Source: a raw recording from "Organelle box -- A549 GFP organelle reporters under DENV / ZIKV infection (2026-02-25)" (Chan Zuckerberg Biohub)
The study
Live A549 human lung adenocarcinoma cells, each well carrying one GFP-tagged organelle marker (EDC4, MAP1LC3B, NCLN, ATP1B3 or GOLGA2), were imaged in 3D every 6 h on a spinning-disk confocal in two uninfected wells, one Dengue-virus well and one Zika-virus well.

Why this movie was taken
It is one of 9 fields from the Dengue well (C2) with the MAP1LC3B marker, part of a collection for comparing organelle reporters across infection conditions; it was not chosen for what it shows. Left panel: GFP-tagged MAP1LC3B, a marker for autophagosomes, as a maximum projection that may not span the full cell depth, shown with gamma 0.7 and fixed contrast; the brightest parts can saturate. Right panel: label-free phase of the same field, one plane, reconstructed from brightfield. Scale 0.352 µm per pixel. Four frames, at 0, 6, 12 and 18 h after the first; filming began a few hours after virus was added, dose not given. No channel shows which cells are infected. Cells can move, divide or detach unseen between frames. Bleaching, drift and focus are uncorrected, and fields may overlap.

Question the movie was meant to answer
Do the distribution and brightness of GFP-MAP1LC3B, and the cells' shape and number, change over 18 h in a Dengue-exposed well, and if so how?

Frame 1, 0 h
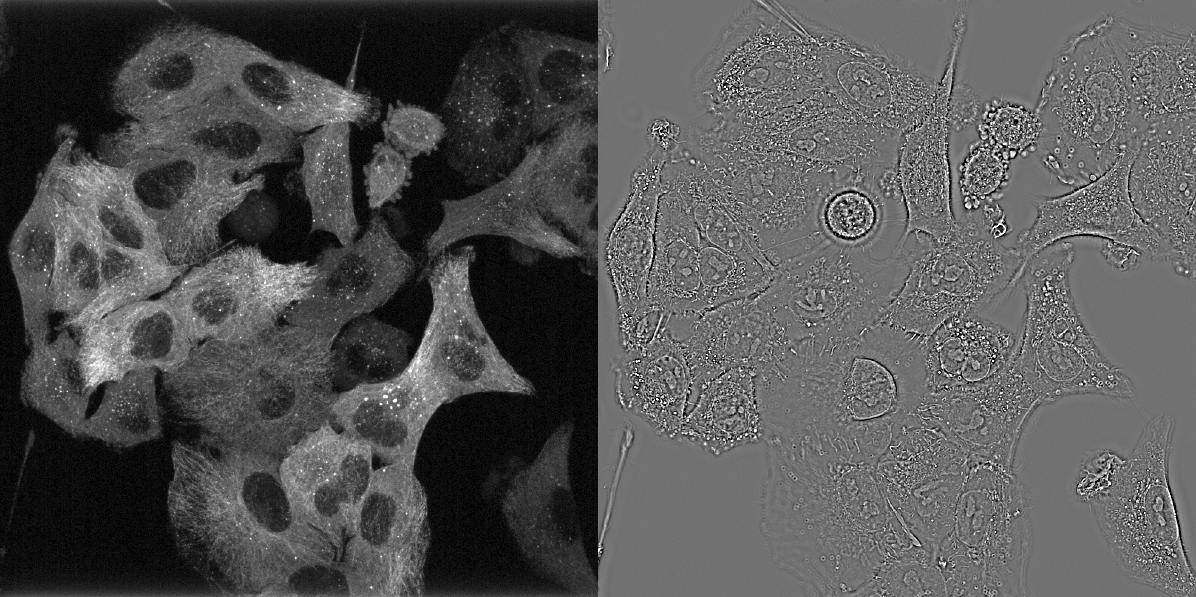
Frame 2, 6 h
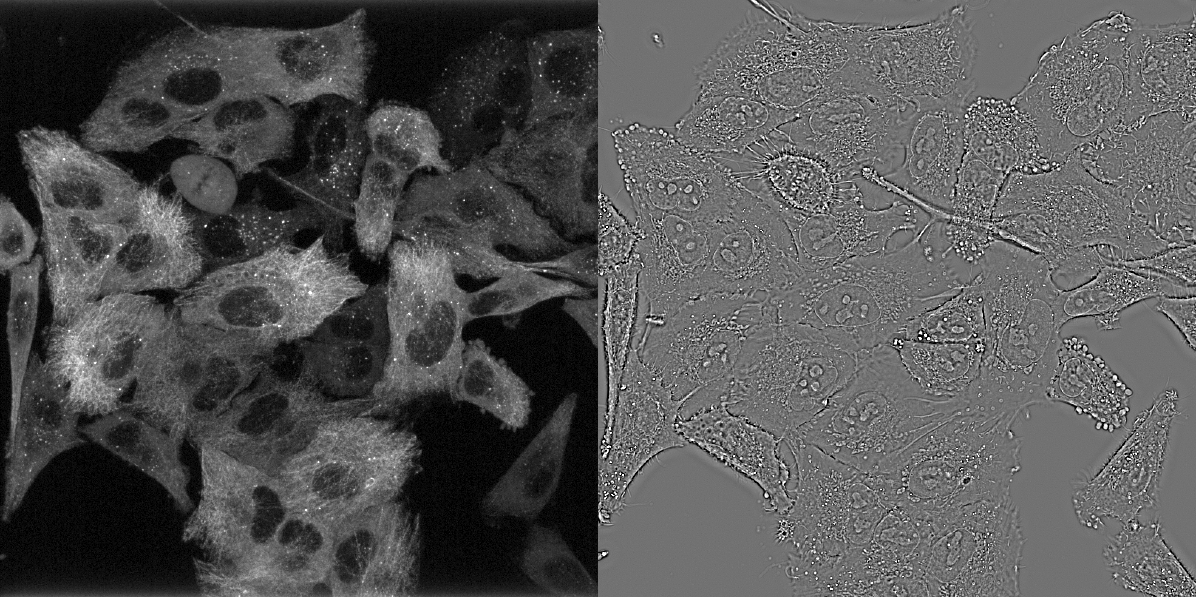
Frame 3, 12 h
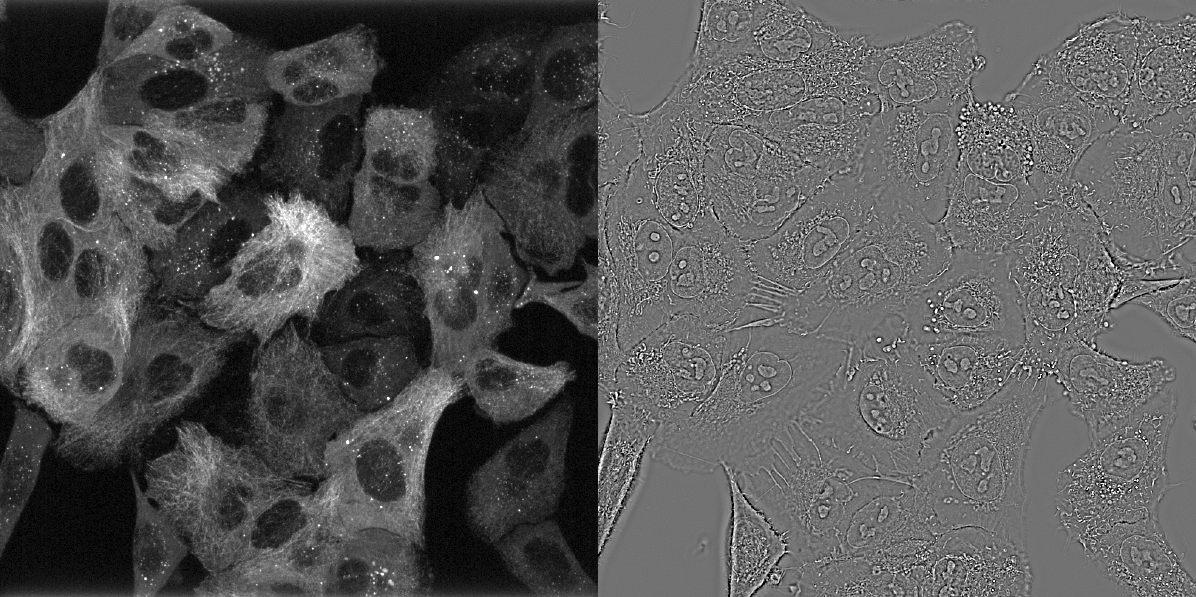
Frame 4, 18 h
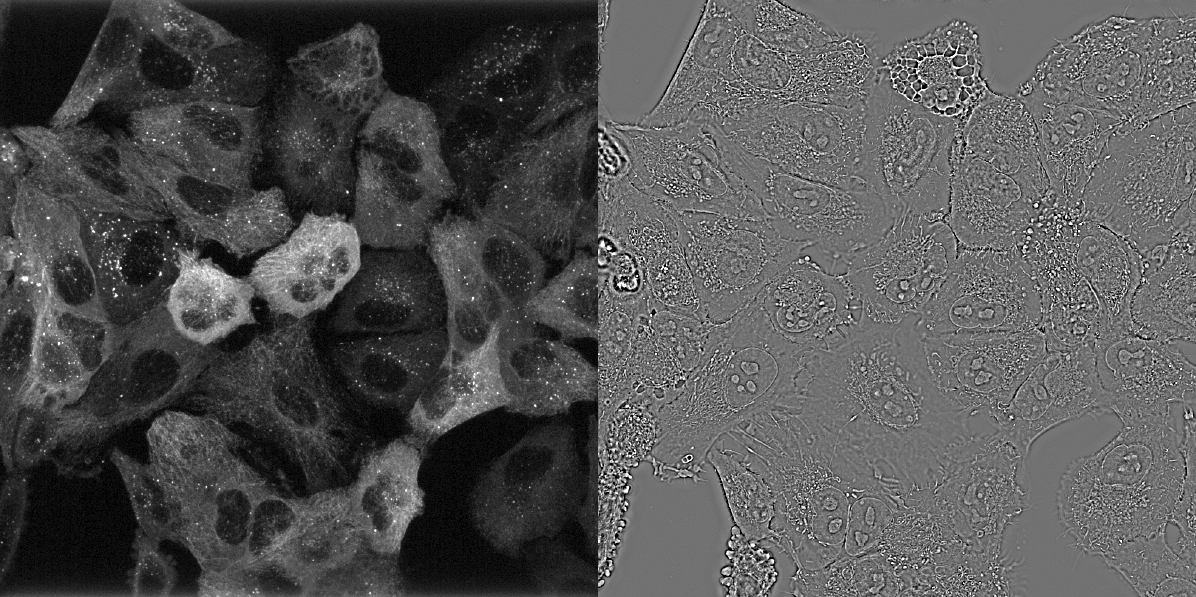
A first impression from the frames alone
One cell fills with vacuoles within 6 h, with LC3B-containing cytoplasm reduced to a mesh between them. At 18 h one cell is packed with large phase-clear compartments. No vacuolated cell is evident there at 12 h, and its neighbours look ordinary. The LC3B signal lies between compartments without obvious bright rims, so giant autophagosomes or strong LC3 lipidation on the vacuole membrane seem less likely than swollen endolysosomes, macropinosomes or dilated ER. Flavivirus infection can cause ER-derived vacuolation in other cells. A similar cell in a second Dengue field adds interest, but infection is unmarked and the sample is tiny.

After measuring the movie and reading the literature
Some cells in the Dengue well foam up
At the last time point, six human lung cells (plus one doubtful one) across three fields of a single Dengue-exposed well were packed with clear bubbles a few micrometres wide, where the autophagy marker was dimmer in all four cells measured; none was seen in two uninfected fields, but whether the virus caused it is untested.

The first reader saw one cell at the upper free edge become a foam of clear compartments by 18 h. That is real. Phase shows a nucleus and granular core ringed by polygonal lumens; six hours earlier there was no foam and an ordinary-looking cell lay there. That it is the same cell is likely, not certain: the earlier one shows two dark GFP areas, the later one clear nucleus.

It is not isolated. Across 3 of 3 Dengue fields, all from one well, I count six clear foamy cells and one partial, only at 18 h. There were none in 2 of 2 uninfected fields, and none of the same form in 1 Zika field, which has other clear spaces and debris. This scoring was by eye and unblinded. An enclosed-lumen detector agrees only in part: 19, 52 and 63 lumens in Dengue fields at 18 h against 0 and 2 uninfected, but also 31 in Zika and 10 in one uninfected field at 0 h, and it fires on rounded or blebbing cells. Three other measures failed or were not specific. Two Dengue cells match in place at 12 h, one by shape and fibrous LC3, against migration.

The LC3 signal is dimmer over lumens in 4 of 4 cells (ratio 0.60-0.73; shifted controls about 1) and has no peak at the edge. It is not absent: in the main cell the innermost lumen pixels are bright. A rim of half the cytoplasmic brightness would have shown; a weaker one might not. Giant autophagosomes are thus unlikely. A maximum projection can hide a rim but not make these holes; a single phase plane could miss earlier vacuoles at another depth, though the 12 h GFP shows no holes either.

Cause and membrane are untested. There is one Dengue well, no infection marker and no ER or endosome label, and density is not matched. Swollen ER and endolysosomes or macropinosomes are about equally likely. The nearest paper opened reports paraptosis-like vacuolization in Zika-infected human myoblasts; A549 cells can foam under a drug (abstract). The main Zika paper could not be read, and there is no source paper. What remains new is a small case: LC3-dim foam in a Dengue-exposed A549 well. Blind scoring of all 36 LC3B fields and of the NCLN (ER) wells would decide: NCLN lining the lumens supports ER swelling, NCLN only between them points to endolysosomes or macropinosomes.

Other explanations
(1) Well-specific stress rather than virus (medium, handling, density, light): about 25%; one Dengue well cannot exclude it, and uninfected2_8 is visibly sparser, so density is not matched. (2) Sporadic vacuolation unrelated to treatment: about 15%; only 2 of 18 uninfected fields were opened, and uninfected1_6 has cells with many small bright granules and up to 10 detected lumens in one frame, though without a cluster. (3) An already vacuolated cell migrating in: about 10% for the main cell, less for the two matched cells; no foam is seen anywhere in the three Dengue fields at 12 h by eye. (4) Giant autophagosomes or strong LC3 lipidation on the vacuoles: about 5%; no rim in 4 of 4 cells, but a weak rim could hide in diffuse GFP. (5) Lipid droplets: under 5%; lumens are polygonal, dark and several um wide. (6) Focus, projection or reconstruction artefact: under 3%. Phase is one plane and its filter can sharpen walls, so phase alone could miss vacuoles at another depth at 12 h; but the separately acquired GFP projection shows matching dim areas at 18 h and ordinary texture at 12 h. A maximum projection would fill holes and could blur a weak rim, not create holes.

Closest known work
Nearest opened: PMC7508361 (passages read), Zika in primary human myoblasts: caspase-independent, paraptosis-like cytoplasmic vacuolization, with EM. Same: a flavivirus and heavy vacuolation. Different: Zika, muscle cells, and the membrane studied by EM. PMC6971992 (passages read): review of Zika ER-derived vacuoles and paraptosis-like death, citing time-lapse and EM. PMC9555206 (passages read): Zika vacuoles in neural progenitors. Monel 2017 EMBO J (PMC5470047): attempted, not in the open collection, known only through those papers (HeLa, fibroblasts, astrocytes); whether it tested Dengue was not seen. PMC8121593 (opened by keyword, no passage matched; abstract): Dengue exposure vacuolates monocytic phagocytes in blood culture; same virus, other cells. PMC9640912 (keyword search only): live ER reporter in Dengue infection; no match for vacuol, dilat, swell or A549. PMC11496782 (passages read): label-free imaging of Japanese encephalitis virus in Vero cells; convoluted membranes, no foam in the passages read. PMC9267113 (abstract only): drug-induced macropinosome vacuolation in A549. PMC6616448 (keyword search): Schwann cells; no passage on vacuoles. Left as new: foam with dim LC3 and no strong rim, in a Dengue-exposed A549 well, seen within one 6 h interval.

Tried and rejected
Threshold-based closed-lumen detector: no cluster in any movie, so it missed the visible case. Hole-filling detector: clusters in DENV_2 and DENV_8, none in the main cell. Dark-blob density: fired on round, mitotic and blebbing cells in several conditions; the main field scored higher at 0 and 6 h than at 18 h (100, 102, 84). The ray-based detector finds the main cell, but clusters at DENV_2 f4 (546,294) and DENV_8 f4 (383,439) centre on rounded cells, DENV_2 f3 on a blebbing cell and ZIKV_5 f3 on debris, so raw cluster counts were not used as cell counts; its DENV_8 (319,470) cluster is at the cell scored as partial. Not run: blind scoring, counts of all cells, the remaining listed movies (only five could be opened), other markers and z-stacks.

